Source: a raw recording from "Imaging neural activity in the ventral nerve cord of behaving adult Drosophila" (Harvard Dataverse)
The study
The authors open the dorsal thorax of adult flies to image nerve cord neurons and neck-connective axons by two-photon microscopy while the tethered fly moves its legs on an air-supported ball.

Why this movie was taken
It is one whole trial of many, collected to assess Moonwalker Descending Neurons (MDNs), a pair whose artificial activation was already known to make flies walk backwards. The female expresses GCaMP6s (cyan, calcium) and tdTomato (red, activity-independent) with the MDN line; white means both. Left: x-z cross-section of the neck connective, 0.123 µm/px horizontally, depth vertical (scale unknown, spots elongated by the optics). Spots are not individually identified, may include other axons, and the fly's left and right are unrecorded. Cyan rising relative to red reports calcium; changes shared by both suggest tissue motion, which is not corrected. Frames are smoothed means of two scans at fixed contrast. Right: simultaneous infrared side view, one snapshot per frame; yellow is a computed tint marking pixels that moved during that frame. Steps and walking direction are not resolved. 300 frames, 0.821 s apart, 0-245.4 s; no air puff registered. The trial was not chosen for its content and may be uneventful.

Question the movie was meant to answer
Does calcium in these axons change over the trial, and how does any change relate to the fly's movement?

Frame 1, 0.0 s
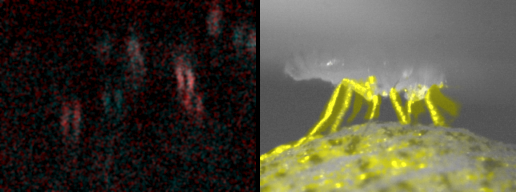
The fly is moving its legs vigorously while its brightest labelled axons show little calcium signal relative to their structural marker. Descending neurons have cell bodies in the brain and send axons through the neck connective to the nerve cord, where local interneurons and motor neurons coordinate the legs. From other work, activating MDNs makes flies walk backwards; this trial asks whether calcium in axons labelled by the MDN line changes with spontaneous movement.

Spikes open voltage-gated calcium channels, and GCaMP6s brightens as it binds the calcium that enters. It decays over about a second or more, so it reports recent activity rather than single spikes or steps. tdTomato marks the same axons regardless of activity.

In cross-section, the two strongest axon groups are tdTomato-dominated, others carry a more even mixture, and a faint central group is mainly GCaMP6s. Expression levels may differ between axons, so these ratios are a baseline to follow, not a ranking of activity. Several profiles look doubled side by side, probably because the connective shifted between the averaged scans as the fly moved.

Front, middle and hind legs and the ball surface all changed during this frame, consistent with walking, though its direction is unknown. Whether any axon is engaged cannot be judged yet.

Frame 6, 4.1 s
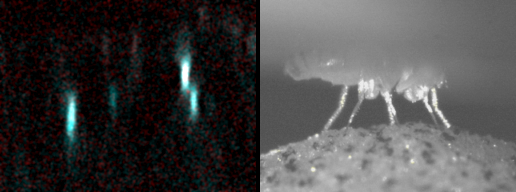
Calcium rises in the two strongest axon groups as the fly stops walking, and it stays high while the fly stands still. At 0.8 s, with the legs still moving, both groups already carry more GCaMP6s signal. Leg and ball movement then fades by 2.5 s and is nearly absent by 3.3 s, while GCaMP6s climbs further and comes to dominate tdTomato.

The doubled profiles merged as the fly slowed, supporting the motion explanation. That sharpening brightens both markers, but it cannot explain GCaMP6s pulling ahead of tdTomato. The central axons and fainter upper ones show no comparable rise, so the change is selective.

The two groups rise almost together, which suggests shared input, perhaps from the brain. Slow GCaMP6s kinetics can delay the peak, but a signal still this high after about two seconds of little movement suggests continued spiking. These axons therefore do not simply follow leg movement; they may be engaged by stopping or standing, or released from suppression during walking. One transition cannot separate these.

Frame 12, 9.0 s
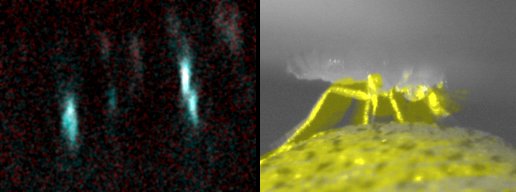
Calcium stays high in both strong axon groups while the fly stands still until 6.6 s, and it is still high when the fly moves again. More than three seconds of standing is longer than a brief burst should last as GCaMP6s decays, so continued spiking during standing is now more likely. A diffuse profile near the upper edge appears in both markers, which fits tissue shift rather than activity.

By 7.4 s the legs and ball are moving vigorously, and by 9.0 s a leg beneath the abdomen, probably a hind leg, reaches far back over the ball. GCaMP6s shows no clear jump before or at this onset, so the axons give no visible start signal. Nor has it begun to fall: relative to tdTomato it remains at its standing level in the single-profile group and the upper stacked axon, and the lower stacked axon only wavers. Both groups look slightly paler, but motion smears both markers, and the brightest cores reach the display ceiling, which could hide a small change. The axons therefore stay loaded with calcium for more than a second into movement. Slow indicator decay or some continued spiking could explain this, so suppression by walking cannot yet be judged.

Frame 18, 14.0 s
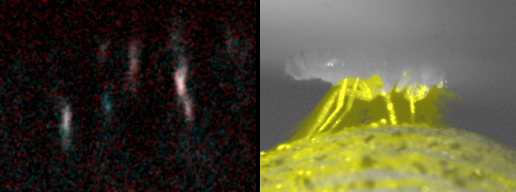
Calcium drains from both strong axon groups while the fly keeps moving its legs, returning them toward their state at the start of the trial. GCaMP6s still dominates at 9.8 s, falls clearly from 10.7 to 12.3 s, and is roughly matched or exceeded by tdTomato at 14.0 s. tdTomato persists, so loss of focus alone cannot explain the fall. The faint central axon keeps its weak GCaMP6s signal, so the change remains selective.

The decline becomes obvious about three seconds after movement resumed. Spiking probably dropped around or after walking onset, with pumps then clearing calcium and GCaMP6s releasing it slowly; exact timing is lost in that lag. The group with two stacked profiles becomes tdTomato-rich first, but differing expression could explain this.

A second low-calcium state during movement strengthens the inverse relation with walking, through inhibition or lost standing-related drive. If these are MDNs, backward walking would be expected to raise their calcium, but direction is unresolved.

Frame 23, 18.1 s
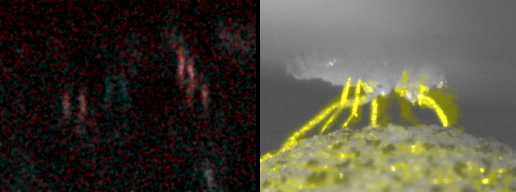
Calcium in both strong axon groups falls to a low level while the fly keeps moving its legs. GCaMP6s loses further ground from 14.8 s, and by 15.6-16.4 s tdTomato dominates both groups, as it did during movement at the start of the trial. The single-profile group reaches this state only about a second or two after the stacked one, so their different timing in the last note need not mean different activity; shared loss of drive remains plausible.

The ratio then holds low through 18.1 s, after GCaMP6s has had time to decay, so spiking probably stays reduced during sustained movement rather than pausing only at its onset. The central axon keeps its GCaMP6s-rich signal, which argues against a general loss of that channel.

At 18.1 s the ball surface changes less and a hind leg stretches far back, perhaps as walking slows. Doubled, dimmer axons and new profiles in both markers fit a shift of the connective. No calcium rise accompanies this.

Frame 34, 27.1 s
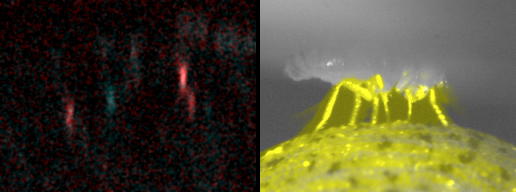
Calcium rises slightly and briefly in both strong axon groups, then falls to its lowest ratio so far as the fly moves vigorously. GCaMP6s starts to gain on tdTomato by 19.7 s, in all three strong profiles, and peaks around 22-23 s, when the upper stacked axon has roughly doubled its ratio. The gain fades from 23.8 s, and by 27.1 s tdTomato clearly dominates again. The central axon does not follow.

The rise stays below the standing level. It begins within about two seconds of the moment when ball movement eased at 18.1 s, and front legs reach forward off the ball around 19.7-21.3 s while other legs keep stepping. Given GCaMP6s lag, a brief partial release of drive during this slower, uneven movement is plausible, although one small event cannot establish the link. It also shows that low calcium is not absolute whenever the legs move: posture or type of movement may matter. The later fall accompanies stronger leg and ball movement, supporting the inverse relation. New upper profiles at 23.0 s carry both markers, consistent with tissue shift.

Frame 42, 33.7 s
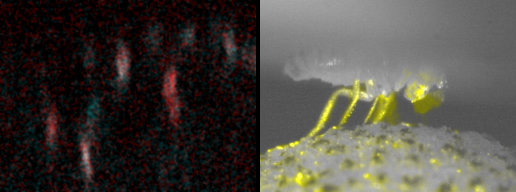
Calcium stays low in both strong axon groups through several seconds of uneven movement, and has not risen as the fly slows at 33.7 s. Ball movement weakens around 29.5-30.4 s, strengthens at 31.2 s and weakens again, yet tdTomato dominates throughout. Brief slowing is therefore not enough to raise calcium visibly, whether because drive stays low or because GCaMP6s needs longer to report a change.

At 33.7 s the ball is much quieter. The supporting legs move less, while movement continues around the head, probably from raised front legs; grooming is possible but unproven. If low calcium persists in this state, these axons may be suppressed by leg movement more generally, or need true standing to be driven, but one frame is too early to judge.

Two strong profiles now stand out, one below the central axon and one above it. Both carry both markers and appear as the familiar axons shift sideways together, so the connective probably moved other axons into the imaged section rather than activating them.

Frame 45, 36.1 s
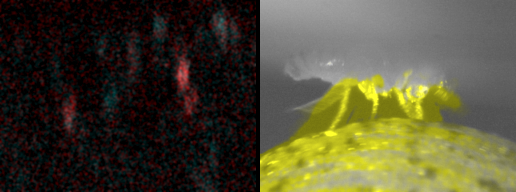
Calcium stays low in both strong axon groups through a brief pause, and the fly then resumes vigorous leg movement. At 34.5 s the ball is almost still and the hind legs barely move, while legs nearer the head keep moving, yet tdTomato still dominates both groups. In the first stop, GCaMP6s was already rising before the legs fell quiet, so indicator delay alone is a weaker explanation here. Slowing or supporting the body on still hind legs therefore seems insufficient; these axons may need all the legs to be quiet, a longer stop, or a different behavioural state.

By 35.3 s all visible legs are moving, and by 36.1 s the ball surface streaks as it turns fast. The ratio stays low, as in earlier walking-like bouts.

The two extra strong profiles disappear or fade in both markers as the familiar axons shift back sideways, supporting posture-linked displacement of the connective rather than activity.

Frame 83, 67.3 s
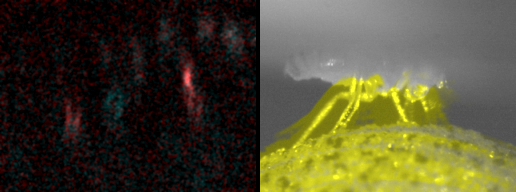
Calcium remains low in both strong axon groups during about half a minute of mostly vigorous leg and ball movement. tdTomato dominates throughout most of this period, so the reduced drive lasts well beyond GCaMP6s decay.

The main exception comes as ball movement eases. At 46.8 s the ball is slightly quieter and the ratio is still low; at 50.9-51.7 s the ball slows much more with the legs still moving, and GCaMP6s gains on tdTomato. The upper stacked axon roughly doubles its ratio by 51.7-53.3 s, and the single-profile group and lower stacked axon rise by about half, so the event is shared but unequal. The gain fades by 55.0 s as the ball moves strongly again. This resembles the small rise near 21 s and hints that drive partly returns when walking slows, but it is far weaker than during standing, and the brief slowing near 34 s produced none.

A second, smaller rise at 57.4-58.3 s is confined to the upper stacked axon, while the legs stride vigorously and ball movement dips for only one frame. Drive can therefore flicker without any clear slowing, and this axon is the likeliest to show it.

The central axon shows no matching rise; its broadened profile at 67.3 s accompanies doubling of the single-profile group, which suggests tissue motion.

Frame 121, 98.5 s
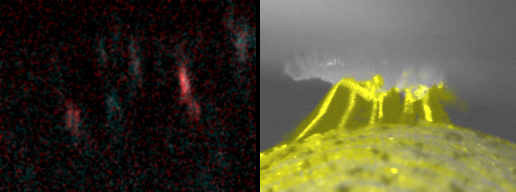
Calcium stays low in both strong axon groups for most of another half minute of leg movement, with one short rise at 91-94 s. tdTomato dominates at 72.2 s and again at 82.9-87.8 s. At 78.0 s and 87.8 s the ball moves less, but neither moment shows a strong rise; the upper stacked axon pales only faintly around 76-79 s. Slower movement still does not reliably bring drive back.

By 91.1 s the upper profile of the stacked group has about doubled its ratio within one frame, and it stays raised to about 94 s, nearly white while sharp. The lower profile and the single-profile group pale only slightly, hinting that the stacked profiles are separate axons with different drive or expression. The fly does not pause before this: the legs keep stepping and the ball keeps turning, only somewhat less at 90.3-91.1 s. The rise therefore needs no halt, and probably reflects a short burst during walking, perhaps linked to a change of speed or direction that these frames cannot show. By 95-98.5 s tdTomato dominates again.

The upper profiles drift or fade in both markers, as expected if the connective is deforming, and the central axon shows no matching rise.

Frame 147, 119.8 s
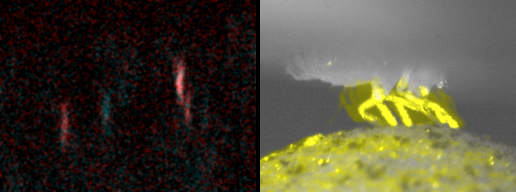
The fly walks vigorously with low calcium in both strong axon groups, and the upper axon of the stacked group shows a modest rise several seconds before the fly abruptly changes posture. tdTomato dominates both groups from 101.8 to 114 s. At 114.9-115.7 s the upper stacked axon about doubles its ratio while the legs still stride and the ball turns fast, then it declines slowly through 119.0 s. Its lower partner pales clearly for only one frame, and the single-profile group hardly changes, as near 91-94 s, supporting different drive or expression within the stack. Again the rise comes during walking, without a preceding slowdown.

At 119.8 s the legs are bunched beneath the body and their visible tips seem clear of the ball, which moves less. The fly has probably let go of or lost the ball, though a startle or flight-like leg posture is possible. The calcium rise began about five seconds earlier and was already receding, so this posture cannot have caused it. Leg movement without ground contact could now help separate walking from leg motion itself.

The central axon keeps its GCaMP6s-rich state, while the upper profiles fade in both markers, consistent with connective shift.

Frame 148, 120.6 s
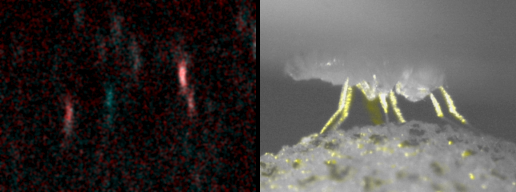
The fly has regained its stance on the ball within a second, and calcium in both strong axon groups is still low. The legs are spread again and most reach the ball, which has almost stopped turning. The legs moved only slightly, apart from one beneath the thorax that probably stepped or was repositioned. The bunched posture was therefore brief, too short to separate leg motion from walking given GCaMP6s lag.

tdTomato still dominates both groups. The ratios have not fallen, and if anything are slightly higher than a frame ago in all three strong profiles, but the step is close to the frame-to-frame scatter. Neither losing the ball nor recovering it has yet brought a clear calcium rise.

This quiet stance resembles the first stop, so it tests the standing idea: calcium should climb over the next seconds if the fly stays still. The upper profiles return in both markers as the familiar axons shift together, consistent with posture moving the connective.

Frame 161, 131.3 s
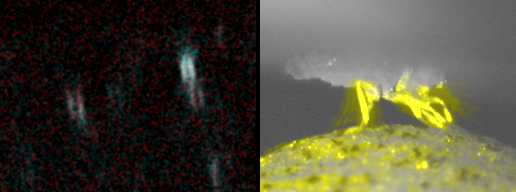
Calcium climbs in both strong axon groups as the fly stands, then takes a further step as it starts moving again. All legs and the ball are still from about 121.5 to 128.0 s. GCaMP6s rises steadily in all three strong profiles over the first five seconds, and by 126.4 s it matches tdTomato in both stacked axons and has more than doubled in the single-profile group. This supports the standing idea, but six seconds of stillness bring a weaker and slower response than the first stop, so drive during standing varies.

The climb levels off from 126.4 to 128.0 s, and movement begins at 128.8 s. By 129.7 s GCaMP6s has gained again in both groups; it dominates the upper stacked axon through 131.3 s, while the other profiles slip back sooner. Because the ratio had levelled off beforehand, a burst near movement onset is plausible, though it could have begun just before. At the earlier onset, already high calcium might have hidden one. These axons may therefore also respond to transitions. The central axon fades rather than rises, and a deeper profile appears in both markers, consistent with tissue shift.

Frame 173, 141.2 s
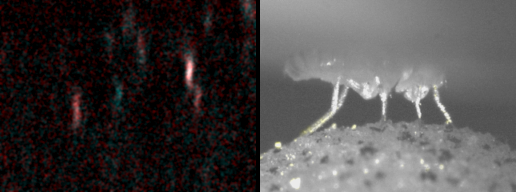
Calcium drains unevenly from both strong axon groups as the fly moves, with one brief return, and goes on falling as the fly comes to rest. The ratio falls in all three profiles to 133.8 s, when ball and leg movement are weak for a moment, then rises again to 135.4 s as movement resumes: GCaMP6s once more exceeds tdTomato in the upper stacked axon and nearly matches it in the others. It falls again by 137.1 s. A second short burst is the simplest reading, after a near-stop and restart like the larger one before it, although lag leaves open whether slowing or restarting drove it.

The ball turns strongly through 137.9 s and slows by 139.5 s, when the hind legs swing far back and appear lifted from it, perhaps to groom or reposition. By 141.2 s the legs and ball are still. tdTomato then dominates all three profiles, with the upper stacked axon last to fall. Unlike the first stop, no calcium rise accompanies this one, so stopping itself does not reliably drive these axons; a delayed rise remains possible.

The central axon sharpens with its GCaMP6s-rich state intact, and upper profiles return in both markers, consistent with the connective settling into another position.

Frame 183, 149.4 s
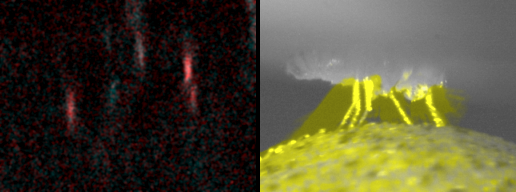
Calcium falls further in the strong axon groups while the fly stands motionless, and does not rise visibly as it starts moving again. The legs and ball stay almost still from 141.2 to 146.9 s. Over that pause the upper stacked axon loses its remaining pale signal, and by 145.3 s tdTomato clearly dominates it, its lower partner and the single-profile group. The delayed rise left open in the last note therefore did not come, even with ample time for GCaMP6s to report one.

This weakens the standing idea: quiet legs are not sufficient to drive these axons, and release from walking-related suppression alone cannot explain the earlier rises. Something that differed between the pauses, perhaps sensory input or an intended movement, may matter more.

Movement begins by 147.7 s and is vigorous at 149.4 s, yet the ratio stays low, so the burst near 130 s is not a routine start signal either, unless it is still lagging. The central axon dims only as movement displaces the axons.

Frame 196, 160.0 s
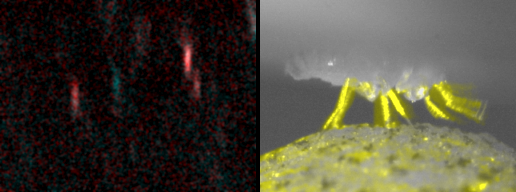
Calcium rises briefly in the strong axon groups during uneven leg movement, most in the upper stacked axon, then falls back toward its low state. tdTomato dominates both groups through 152.7 s, about five seconds after movement began, so this onset brought no burst like the one near 130 s.

At 151.8 s the ball almost stops while the legs keep moving, and by 152.7 s it turns again as the front legs extend ahead of the body, apparently off the ball. At 153.5 s the upper stacked axon is nearly white, and the single-profile group and lower stacked axon are paler too. The gain follows the near-stop by about two seconds, as near 52 s, so drive may have returned briefly as walking eased; GCaMP6s lag cannot exclude the restart or the leg reach instead. From 154.3 s the front legs bend and cross before the head, perhaps rubbing, while calcium is already falling.

The ratio fades over the next seconds, and tdTomato again dominates at 160.0 s, when the ball slows and the front legs reach forward again. A rise over the next seconds would support a link with this behaviour. The central axon sharpens and dims with tissue motion, keeping its GCaMP6s-rich state.

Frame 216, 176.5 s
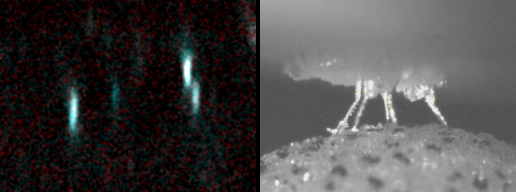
Calcium surges in both strong axon groups as the fly comes to a full stop, the strongest response since the first stop. tdTomato dominates both groups during leg and ball movement from 160.0 to 170.7 s, so the front-leg reach at 160.0 s brought no rise and its suspected link weakens. By 174.0 s the ball is slowing and the legs still move, yet both groups have turned pale; by 176.5 s the legs and ball are still and GCaMP6s dominates.

Because the rise precedes complete stillness and GCaMP6s lags, spiking probably increased while the fly was slowing. As in the first stop, drive may belong to an active halt rather than to standing, which would fit the silent pause at 141-147 s only if that stop arose differently.

The lower stacked axon now responds strongly too, so its earlier weakness need not mean separate input. The central axon shows no rise. A deep profile at 165.8 s carries both markers, consistent with connective shift.

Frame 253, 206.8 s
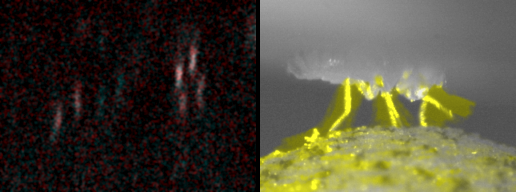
Calcium stays high in both strong axon groups for about ten seconds of standing, then drains while the fly still stands. GCaMP6s dominates at 181.4 and 186.3 s, far longer than its decay after a brief burst, so spiking probably continued well beyond the halt. From about 187 s the ratio falls smoothly over some seventeen seconds, and by 201.9 s the two markers are nearly even in all three profiles.

The feet keep their footholds on the ball, apart from a very slow shared creep, and no step occurs until 205 s, so unseen steps cannot explain the fall. Walking is therefore not required to lower calcium, and an unchanged stance does not hold it up. The fall is also too slow for GCaMP6s unbinding alone: after the first stop the signal was lost within about six seconds. The drive probably ebbs gradually, through adaptation or a fading brain state after the halt; a pause late in such a decline could look silent, as at 141-147 s.

The legs begin to stir at 205.2 s, and by 206.8 s the fly moves vigorously and tdTomato exceeds GCaMP6s in both groups, whose doubled profiles reflect motion. No rise above the scatter marks this onset, unlike the one near 130 s. The central axon does not follow the decline.

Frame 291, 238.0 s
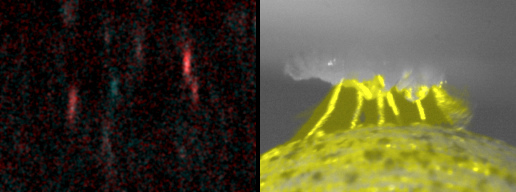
Calcium drops to a low level in both strong axon groups once the fly moves again, and stays low for most of half a minute of leg movement. The decline that began during standing quickens with movement: the upper stacked axon loses about as much of its ratio between 206.8 and 211.7 s as it did in the previous 17 seconds of standing. By 211.7 s tdTomato clearly dominates all three profiles. Movement, or the state that starts it, therefore probably reduced drive further, although the ebb could also have sped up by itself.

The upper stacked axon pales modestly from 217.5 to 221.6 s, and the single-profile group slightly less. This rise starts while legs and ball are moving fast; the ball slows only at 219.1 s, when the front legs reach forward, so slowing cannot have triggered it. tdTomato dominates again from 224 to 238.0 s. Ball movement weakens around 227.3-233.1 s without a matching rise, so slowing short of a halt again proves insufficient.

The central axon stays GCaMP6s-rich, and an upper profile carrying both markers at 222.4 s fits tissue shift. The movement direction remains unresolved, so this low state cannot test the backward-walking role of MDNs.

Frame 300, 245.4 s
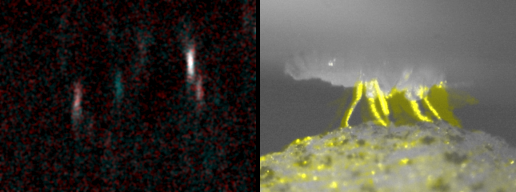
Calcium climbs again in the upper stacked axon, and more weakly in the single-profile group and lower stacked axon, starting while the fly still walks vigorously. The upper axon gains from about 240 s and rises almost steadily, with one small dip at 242.9 s, until GCaMP6s nearly matches tdTomato at 245.4 s, more than three times its ratio at 238.0 s. The single-profile group about doubles over the same seconds. Ball movement is strong at 240.5-242.1 s, weakens from 242.9 s and more by 244.6 s, when the legs draw in beneath the body and keep moving. The doubled profiles at 244.6 s fit displacement of the connective; the central axon shows no clear matching rise.

The rise therefore leads the slowing by two to three seconds, longer than near 174 s, and GCaMP6s lag would place the spiking earlier still. Drive may build up before the fly slows or repositions rather than as a result of it. The trial ends before showing whether a halt follows.

Overall, calcium in these axons clearly changes: it is usually low during sustained movement and highest around two halts. Exceptions in both states argue against a simple walking or standing signal, and suggest a transition or internal state. With axon identity and walking direction unresolved, MDNs' backward-walking role remains untested here.

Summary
Descending axons carry brain commands through the neck connective to leg circuits in the nerve cord. GCaMP6s reports their recent spiking with a lag of about a second or more; tdTomato marks the axons regardless of activity. Calcium in the two strong axon groups moved between low and high states, largely together, suggesting shared input or electrical coupling: from other work, the four MDNs, two per side, fire synchronously through gap junctions (PMC13001486, preprint). Calcium rose as the fly stopped at 0.8-4.1 s, stayed high while it stood and into the next movement, and drained by 18 s. It then stayed mostly low through sustained leg movement, with small, brief rises (22, 53, 92, 115, 153.5, 218 s), clearest in the upper stacked axon. A pause at 121.5-128 s brought a moderate rise that stepped up as movement began, with a second peak at 135 s, but at 141-147 s calcium fell during stillness. The strongest later response came with the halt at 174-186 s, then ebbed smoothly during standing from about 187 to 204 s and faster once the fly moved. Calcium was mostly low again until a rise that began near 240 s, while the fly still walked. The central axon showed no matching rises.

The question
The movie answers this partly. Calcium clearly changes: in the single-profile group GCaMP6s relative to tdTomato rises about eightfold between walking and the two main halts, while tdTomato changes little, which tissue motion alone cannot explain. Calcium is usually low during sustained movement and highest around those halts. The relation is not fixed. Calcium stayed low in the brief stop at 34.5 s and in stillness at 145-147 s, ebbed during standing after 187 s, and rose during active walking near 92, 115 and 240 s. Within movement, its link to ball movement is weak and inconsistent. In two other trials of this fly, halts were again often accompanied by strong rises, yet calcium was low through most of a long initial stand in one. This is correlation with indicator lag. Axon identity and walking direction are unresolved, so the movie cannot show whether MDNs signal backward walking.

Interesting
1. Some halts engage these axons and others do not. Calcium rose before full stillness at 0.8 and 174 s, but not when the fly stopped near 34 or 141 s; near 240 s it rose two to three seconds before the fly slowed. The axons may take part in active stopping or a planned reversal. Confidence is fairly high for the difference, low for its meaning. Aligning calcium to many stops with tracked ball rotation, then silencing MDNs, would test it.

2. Calcium ebbed from about 187 to 204 s with no step taken, so neither walking nor a new stance is needed to end the response, though movement then hastened the fall. Adaptation or a fading brain state could explain this. Confidence is fairly high for the ebb, low for the cause. Recording voltage during long halts, with repeated stimuli, would help.

3. The upper stacked axon often responds more than its lower neighbour (92, 153.5, 245.4 s), though both rose strongly at 176.5 s. They may be different neurons with different thresholds, or differ only in expression. The single-profile group is also richer in GCaMP6s at its deeper end than at its upper end, so it may hold two overlapping axons, which would fit two MDNs per side. Confidence is moderate for the unequal responses, low for the identities. Single-cell labelling and ratios normalised to each axon's own range would separate these.

